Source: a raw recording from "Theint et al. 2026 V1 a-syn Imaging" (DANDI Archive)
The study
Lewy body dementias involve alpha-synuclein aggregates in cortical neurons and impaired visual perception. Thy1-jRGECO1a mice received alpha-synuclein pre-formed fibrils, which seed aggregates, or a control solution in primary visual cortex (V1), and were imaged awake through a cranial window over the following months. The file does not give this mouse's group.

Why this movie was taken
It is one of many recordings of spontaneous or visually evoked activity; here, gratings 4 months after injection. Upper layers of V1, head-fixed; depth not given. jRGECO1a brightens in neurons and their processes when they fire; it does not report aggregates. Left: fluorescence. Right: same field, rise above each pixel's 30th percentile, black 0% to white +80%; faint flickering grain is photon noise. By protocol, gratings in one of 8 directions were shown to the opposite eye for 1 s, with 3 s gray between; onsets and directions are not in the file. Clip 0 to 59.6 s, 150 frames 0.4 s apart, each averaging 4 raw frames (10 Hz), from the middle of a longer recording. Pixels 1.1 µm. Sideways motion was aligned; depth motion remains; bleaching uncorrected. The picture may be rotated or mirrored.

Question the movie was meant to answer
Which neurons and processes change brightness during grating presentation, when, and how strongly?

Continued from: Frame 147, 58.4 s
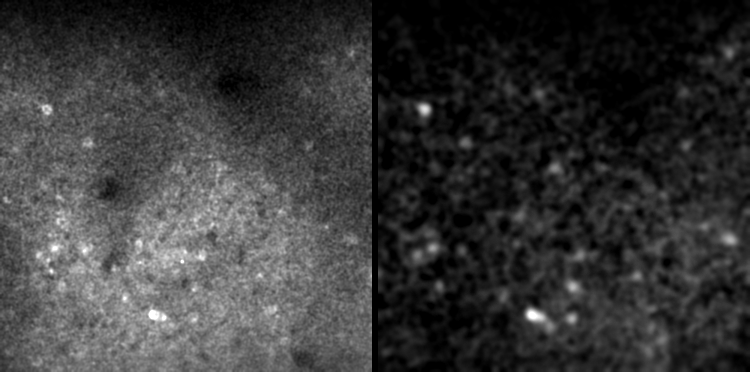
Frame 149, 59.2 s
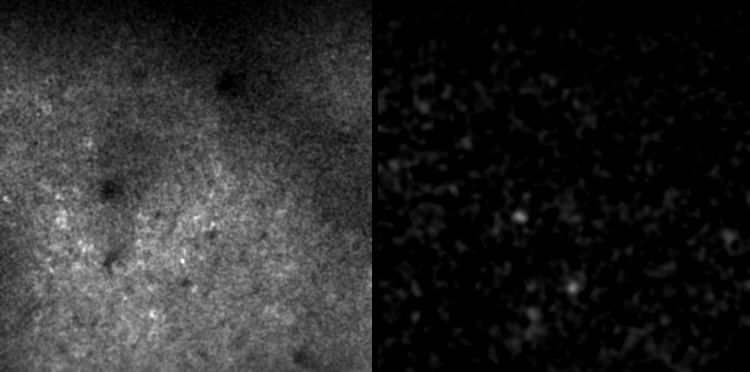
The latest joint event recruits further cells for 0.4 s, then nearly disappears. At 58.8 s a soma right of the central dark patch, indistinct at 58.4 s, becomes strong, while one above and right of the two-lobed soma and one at the right margin climb. Meanwhile the two-lobed soma dims slightly and a small neighbour to its right fades. These opposite changes in nearby cells suggest cell-specific spiking and staggered recruitment.

By 59.2 s the strong somata leave faint remnants, the upper-left ring is almost lost and much of the neuropil falls slightly below baseline. Clearance can account for this once spiking stops, since the signal halves in under 0.2 s in these mice (PMC6181368), and the small puncta keep most of their contrast.

Over the clip so far, some neurons do repeat with the 4 s stimulus cycle. The clearest, at the upper right, rose at 13.6, 21.6, 33.6, 53.6 and 58.0 s, always within 0.4 s of the same point in the cycle. Since onsets are unknown, whether that point follows the start or the end of the grating cannot be told, and most strong bursts are less regular.

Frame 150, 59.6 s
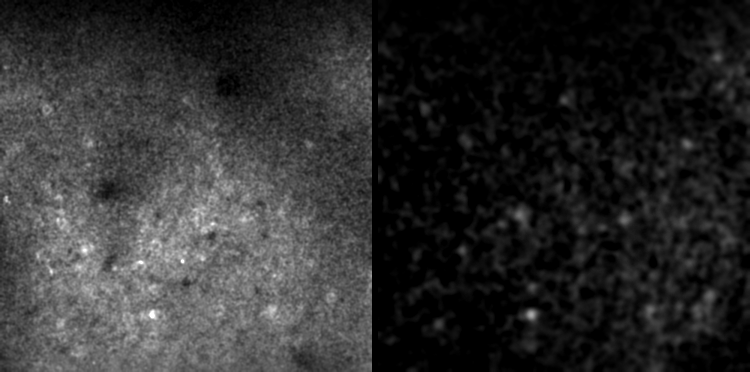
The joint event does not resume, but the two-lobed neuron brightens again, from a faint remnant at 59.2 s to about half the ceiling. Only its left lobe recovers; the right one stays near baseline. Its focus landmarks barely change and calcium left from the 58.4 s burst should have cleared by now, so new spiking is the likelier cause. The unequal lobes support the idea that they are two touching cells, or a cell and a process, that need not rise together.

The neuropil on the right recovers from below baseline to slightly above it, while much of the left stays low. This one-sided lift may be local input to axons and dendrites there, though a small tilt of the plane cannot be excluded. Small rings also show in raw fluorescence, including one at the upper left with little rise, so they are probably near their usual brightness.

Among the other cells, the soma above and right of the two-lobed neuron and the one at the right margin are lost, as clearance predicts, while the soma right of the central dark patch fades only slightly. Scattered weak rises on the right are too modest to indicate another joint event or a grating response.

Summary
Excitatory neurons in this patch of V1 receive thalamic and local cortical input. Spiking admits calcium, so jRGECO1a brightens; in Thy1-jRGECO1a mice the signal then halves in under 0.2 s (PMC6181368), so a burst can vanish within one 0.4 s frame. Sparse, shifting activity dominated, with most of the population near baseline. Brief joint events interrupted this at 1.2, 4.4 to 4.8, 11.6, 16.8, 36.0, 38.8, 44.8, 51.6, 54.0 and 58.4 s, when several somata and the neuropil rose together; the neuropil was brightest at 4.8 and 11.6 s, and the most somata, about thirteen, were raised at 38.8 s. Single cells fired longest: a central neuron held the ceiling from 38.8 to 39.6 s, a lower neuron fired repeatedly (30.0, 32.8, 35.2 to 36.4, 54.0 and 58.4 s), and a lower-left neuron stayed high for about 2.4 s from 50.4 s. Between events the neuropil fell well below its usual level, most deeply at 10.8, 12.8 and 15.2 s, while small steady puncta kept their brightness, so these are probably real lulls. Clear depth shifts are limited to about 24 to 27 s and 54.8 to 56.4 s, where activity is uncertain.

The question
The movie answers this partly. It shows which somata brighten, when and roughly how strongly: many reach about half the +80% ceiling, and about sixteen reach or nearly reach it, where clipping hides their peaks. Neuropil rises are broad but weaker; no individual process could be followed reliably. Onsets and directions are missing, but the 4 s cycle leaves a trace: about a quarter of the active somata vary with a 4.0 s period more than expected by chance, against under a tenth for other periods tried. One group, central and left, is mostly active in one half of the cycle, and a few cells at the lower left and upper right peak about 1 to 2 s later. The clearest, at the upper right, rises near the same point of the cycle in about half of the cycles. This is probably visually driven, but which response belongs to grating onset, offset or direction cannot be read. Many bursts are irregular. Nothing here bears on synuclein, because the mouse's group is unknown.

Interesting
1. Neighbouring neurons are repeatedly co-active. The central pair fires together at 0.0, 1.2 and 11.6 s, and the lower pair at 32.8, 35.6 and 36.0 s, with correlations of about 0.4 and 0.8 over the clip against about 0.1 for most close pairs. Each may share input or belong to a small ensemble. Confidence is moderate; scattered light from one cell into the other is unlikely at their spacing of some 40 µm. Test: correlations against shuffled data across the full recording, per grating direction.

2. Different cells prefer different moments of the 4 s cycle. They may separate grating onset from offset, or be recruited by movement that gratings provoke. Confidence is moderate for the rhythm, low for its cause. Test: recover stimulus times and record running and pupil size.

3. Some small puncta, including one in the lower centre, stay bright from 0.0 to 59.6 s with little rise, even when the neuropil dims. They may be indicator accumulated in lysosomes, which weakens cytosolic signals (PMC4846379). Confidence is high that they are not activity, moderate about identity. Test: depth stacks and LAMP1 staining of the same cells.

